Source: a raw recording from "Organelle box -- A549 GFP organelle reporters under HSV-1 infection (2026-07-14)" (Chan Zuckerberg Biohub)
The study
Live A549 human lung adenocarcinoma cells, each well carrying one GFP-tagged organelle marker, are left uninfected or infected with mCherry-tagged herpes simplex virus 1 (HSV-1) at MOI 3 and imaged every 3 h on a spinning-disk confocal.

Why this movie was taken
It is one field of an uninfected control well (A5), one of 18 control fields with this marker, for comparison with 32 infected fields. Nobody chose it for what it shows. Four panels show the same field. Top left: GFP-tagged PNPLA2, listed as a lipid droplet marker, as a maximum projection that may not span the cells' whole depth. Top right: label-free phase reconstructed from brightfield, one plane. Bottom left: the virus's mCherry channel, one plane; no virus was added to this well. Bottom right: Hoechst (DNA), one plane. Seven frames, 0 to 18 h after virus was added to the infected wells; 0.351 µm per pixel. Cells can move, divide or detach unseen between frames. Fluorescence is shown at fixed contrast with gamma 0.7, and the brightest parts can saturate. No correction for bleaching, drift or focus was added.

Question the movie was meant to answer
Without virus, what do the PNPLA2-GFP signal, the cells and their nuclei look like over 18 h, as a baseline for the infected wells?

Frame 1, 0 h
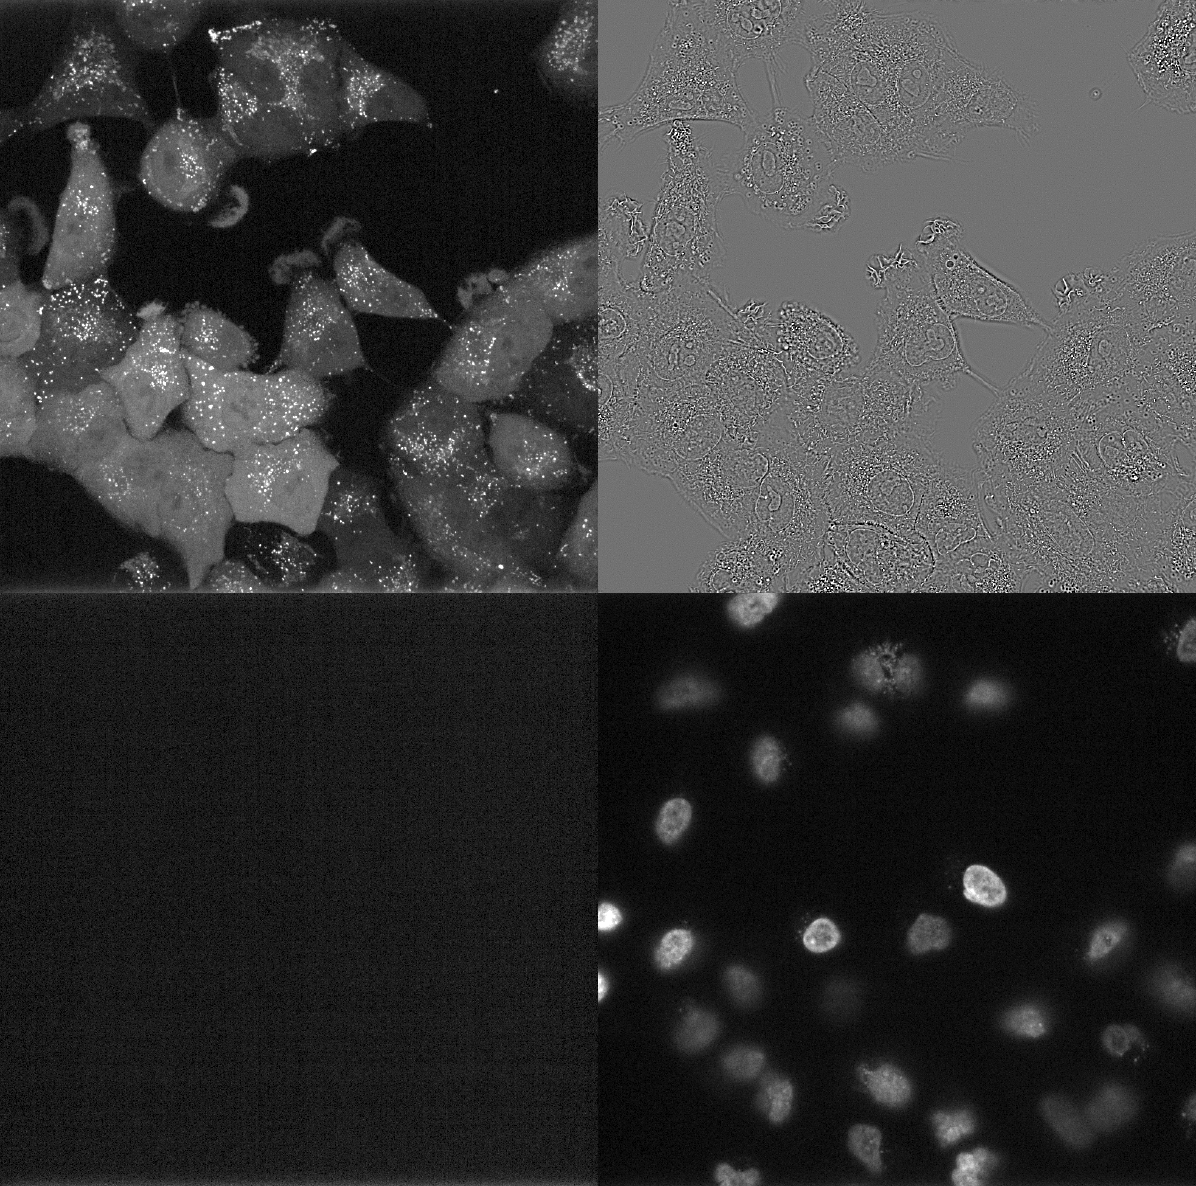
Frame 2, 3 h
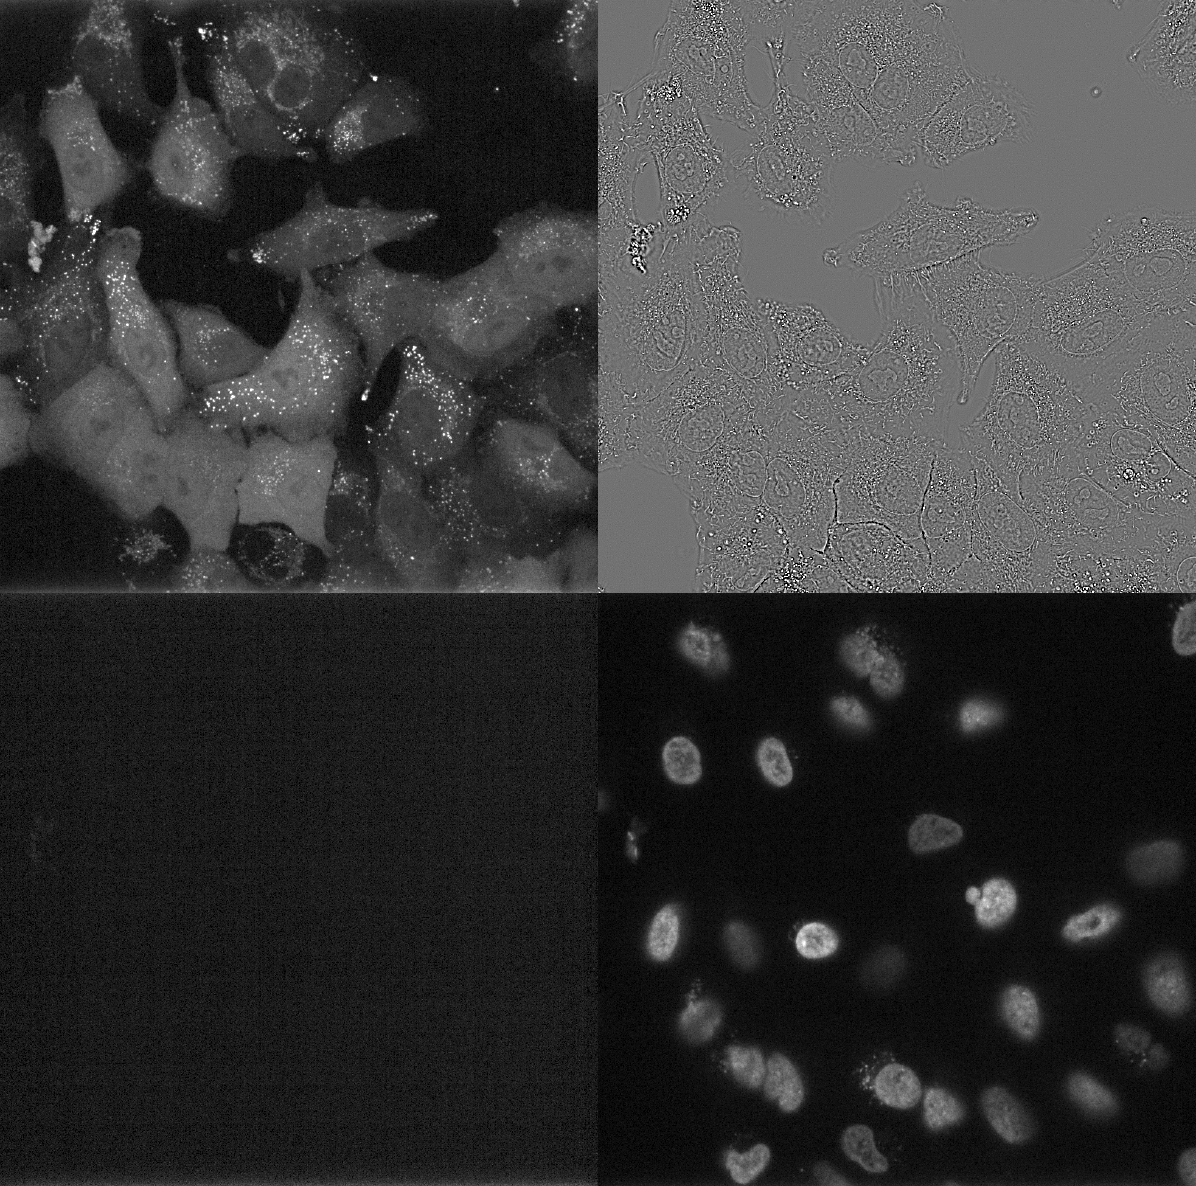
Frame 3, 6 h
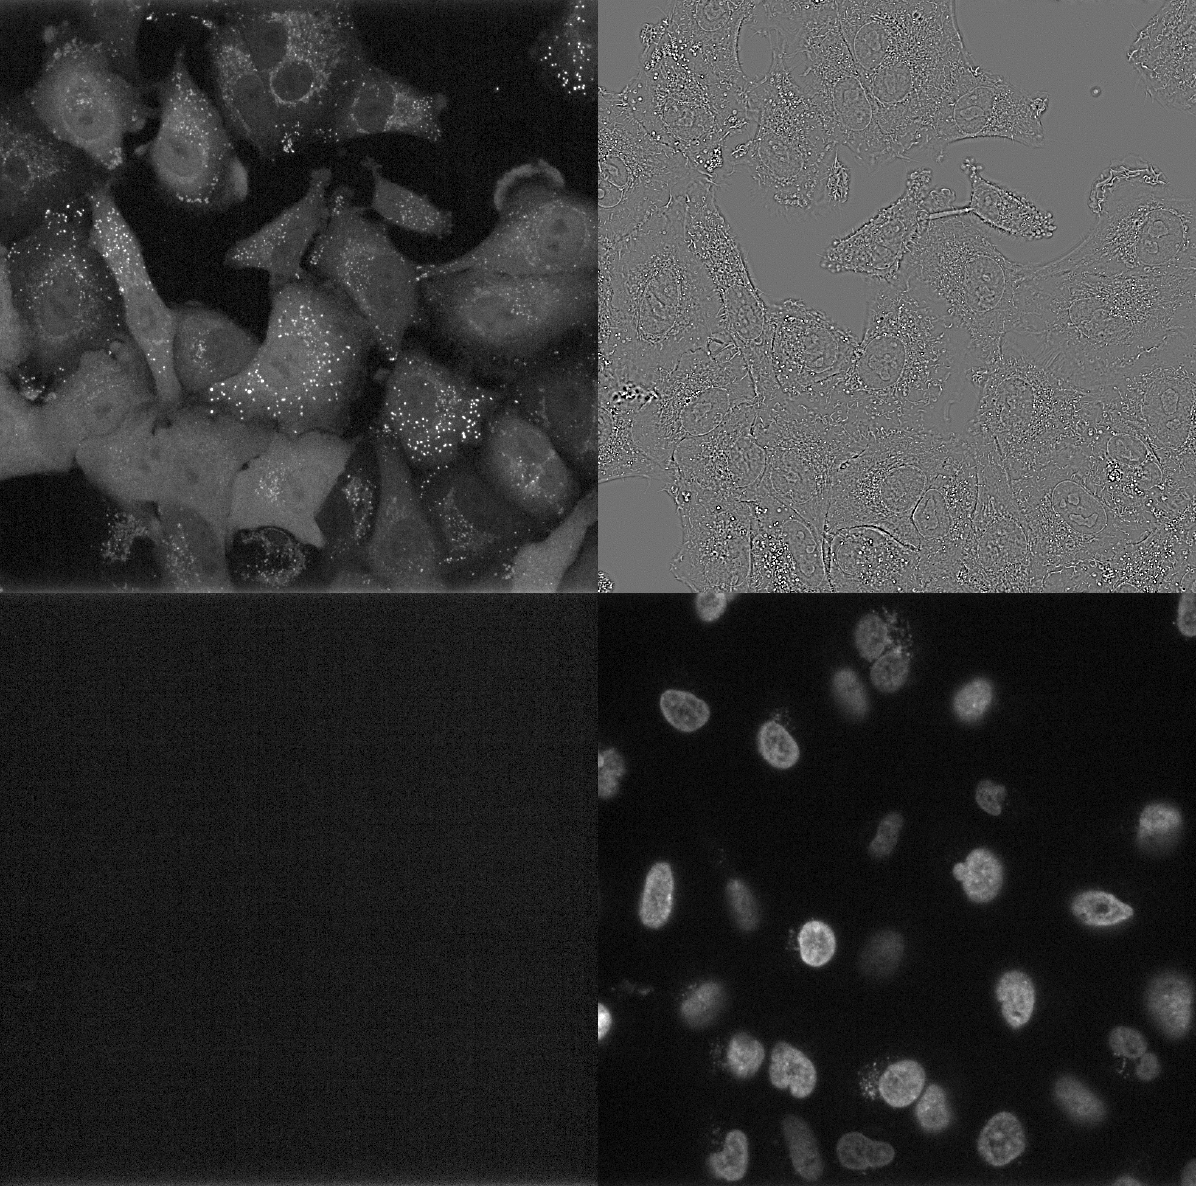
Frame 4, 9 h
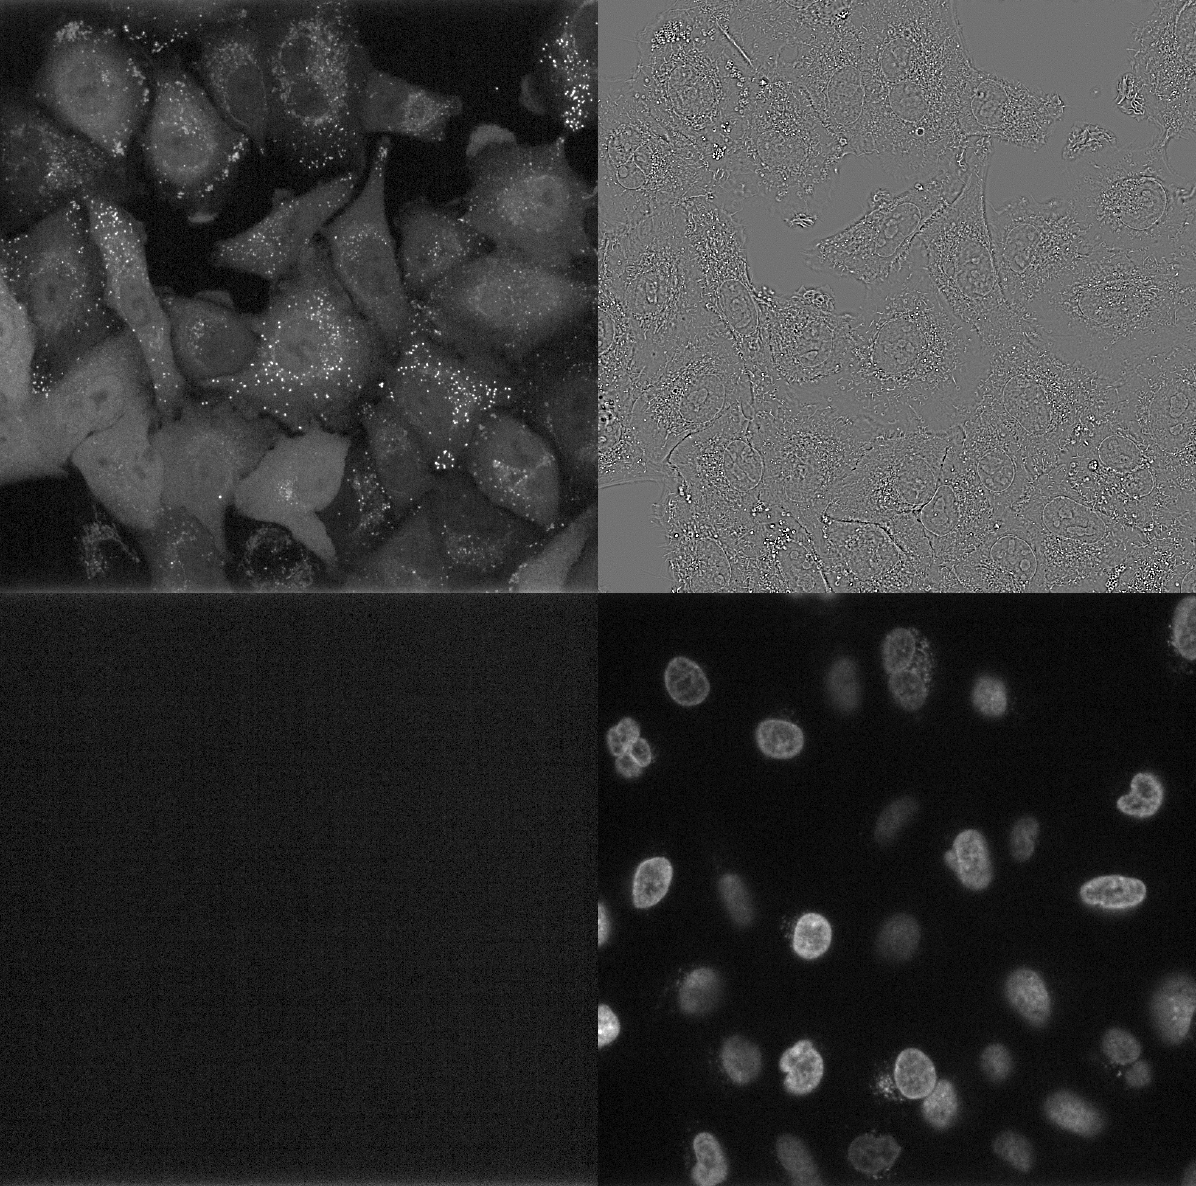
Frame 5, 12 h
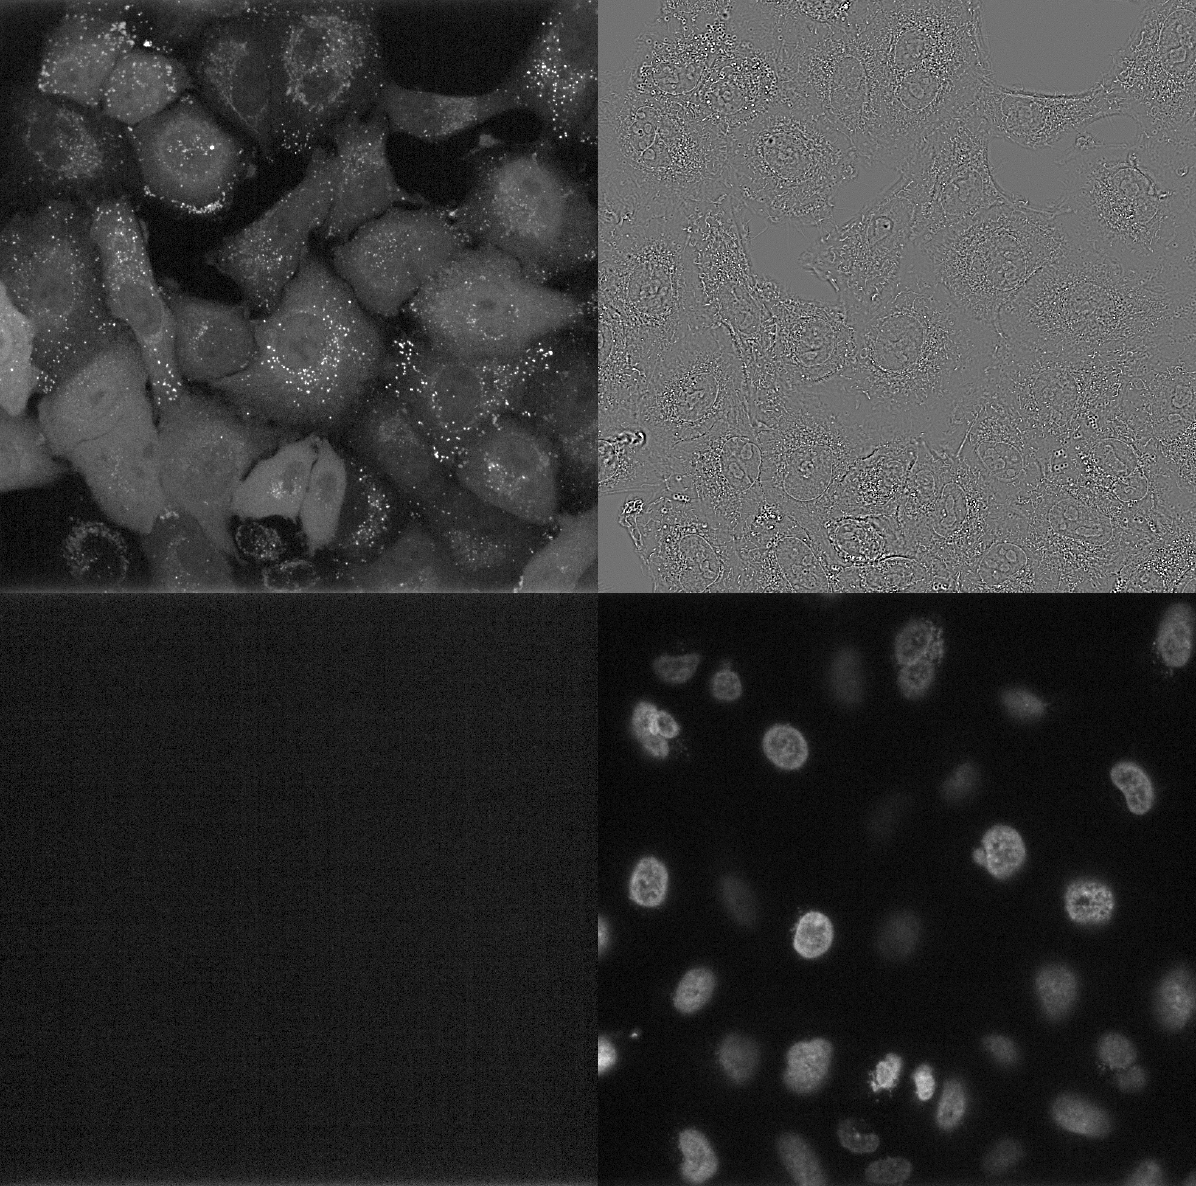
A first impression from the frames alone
Cells with almost no diffuse GFP still show puncta or a network, so part of the punctate signal may not be PNPLA2. Seen: the lower-edge cell is nearly black between its puncta throughout, and from 3 h onward its signal looks more like a granular network around a dark nucleus than isolated droplets. Its bright neighbour never resembles it. Inference: it may not express the tag, so its signal would be autofluorescence of lysosomes or mitochondria; alternatively nearly all its PNPLA2 is recruited to organelles. The first reading matters because the experiment is labelled as weak markers, and it would contaminate every puncta count.

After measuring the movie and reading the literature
Dim cells still show dots and a network
Three followed cell lineages in two uninfected wells have almost no diffuse green signal yet still show green granules and a network, so some of this pattern may be natural cell fluorescence rather than the tagged lipid-droplet protein, though no untagged cells were available to test that.

The tests that would settle this could not be run: there are no untagged A549 cells, no anti-GFP stain and no organelle dye. The only substitute, coincidence of green spots with the Hoechst channel, was negative in all 8 dark cell-frames examined, although it was also weak in a cell where overlap looks visible.

What is seen is clear. PNPLA2 is a lipase with droplet and cytosolic pools, and most cells here show a diffuse green haze plus spots. Two cells at the lower edge nearly lack the haze in all seven frames. Their nuclei measure 30-47 on a linearised scale, against 17-23 for empty ground and 242-337 for the bright neighbour: 5-13% of its signal. They hold spots at 0 h and later a granular or thread-like network. One similar cell, with a thread-like network at 0 h, lies in B_5_4, another well. That makes three followed lineages, clear in one of five other movies opened. In two of three, one dark cell seems to become two, which suits a stable expression state; division across 3 h gaps is inferred.

Across four uninfected fields, the bright-spot fraction in the darkest class is 0.059 (27 of 678 cell-frames, 17 of them from B_5_4), against 0.026-0.112 elsewhere; empty ground and nuclei give nearly zero. Rank correlation with diffuse signal is weak (0.14) and about 62% of spot signal remains at zero diffuse signal by linear extrapolation. This fits a tag-independent component. It also leaves a dependent one: the correlation is positive, spots rise from 0.026 to 0.112 above the 60 level, and at 0 h brighter cells have more spots than dark ones (0.153 against 0.083). Cell-frames are repeated views of the same cells, so the intervals are too narrow.

I judge very low expression 85% likely and autofluorescence as the main remaining signal in these lineages 55%. Recruitment of scarce protein to droplets remains possible, since PNPLA fusions occupy both pools (PMC3669214); the thread-like shape argues against it. Maximum projection can merge granules into an apparent network and gamma makes dim texture look stronger, but neither would empty one cell of haze beside a bright neighbour.

The first reader's observation stands. The claim that autofluorescence contaminates every puncta count does not follow: the source is untested and only these cells were examined closely. The nearest known work that I opened is mitochondrial autofluorescence in GFP filters (PMC3471854), with lysosomal granules as a second case (PMC8973892). No paper accompanies the record. What is left as new is only this particular case: a caution for the baseline.

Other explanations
1. Low PNPLA2-GFP, nearly all recruited to organelles: about 25%. For: PNPLA fusions have droplet and cytoplasmic pools (PMC3669214); limited droplet surface could make spots insensitive to the diffuse pool; the Hoechst-channel test gave no support to autofluorescence in dark cells. Against: the network in B_5_4 is thread-like, unlike droplets. Spots are not raised in proportion to the missing diffuse pool, but recruitment of a small total would not require that. Untested.

2. A little tagged protein on ER or mitochondria: about 12%. For: cells with moderate diffuse signal show a similar network, which autofluorescence in all cells also predicts. Untested.

3. Stress with raised autofluorescence: about 5%. Against: spread for 18 h, with apparent division in 2 of 3 lineages.

4. Noise, edge band, projection or display: about 3%. Cell-free and nuclear controls near zero; recurs away from the edge band. Maximum projection raises the noise floor, merges planes so separate granules can look like a network, and puts spots from above over the nucleus; gamma 0.7 makes dim texture look stronger by eye (inverted for measurement). None of these removes diffuse signal from one cell while its neighbour keeps it. A truncated stack might miss cytosol, but would then be expected to miss organelles too (inference).

5. Hoechst bleed: unlikely; the brighter-Hoechst lower-left nucleus is as dark in GFP as the dimmer one. Virus: none added; mCherry panel shows noise and an edge band only.

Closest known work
Nearest opened: PMC3471854. Unlabelled Leishmania mitochondria are seen with GFP filters, probably flavoproteins; it cites mitochondrial autofluorescence in diverse mammalian cells and asks for unlabelled controls. Same: network-like organelle signal in the GFP channel. Differs: truly unlabelled parasites, MitoTracker overlap shown. Left as new here: only the particular case, low-diffuse cells in an A549 PNPLA2-GFP dataset, with the source untested.
PMC8973892 (opened): autofluorescent granules in CD68-positive lysosomes of mouse microglia confound imaging; identity was stained there.
PMC9445497 (opened): autofluorescence limits low-level endogenous tags; granules and diffuse background differ in spectrum; C. elegans.
PMC11037917 (opened): tagged human iPSC populations are genotypically mixed before cloning; residual puncta not the subject of the passages read.
PMC3669214 (opened): PNPLA-GFP on droplets and in cytoplasm of HeLa; supports the recruitment rival.
PMC7993880 (abstract only): A549 mitochondria often enlarged.
No paper found on PNPLA2-GFP A549 or on A549 granule autofluorescence at such settings.

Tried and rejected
Hoechst-channel spots as proof of autofluorescence: null in 8 of 8 dark cell-frames. The test is insensitive: in the bright neighbour, where overlap looks visible by eye, r exceeded all shifted controls in only 2 of 5 frames. Single Hoechst plane against GFP maximum projection.
First correlations, rho -0.37 to +0.17: rings included neighbouring cells; replaced by checks, which mask pixels of much brighter baseline but may also drop part of a cell.
A check (threshold 25) gave rho 0.20, intercept 23 of mean 29 (80%); not used as headline because shot noise enters at that threshold. The intercept is thus threshold-dependent (62-80%).
Spot decline over time: only 2-9 dark cells per time point; not relied on.
Infected wells: spots fall while cells round up, so uninformative about origin.
Not done: per-lineage statistics replacing cell-frames.

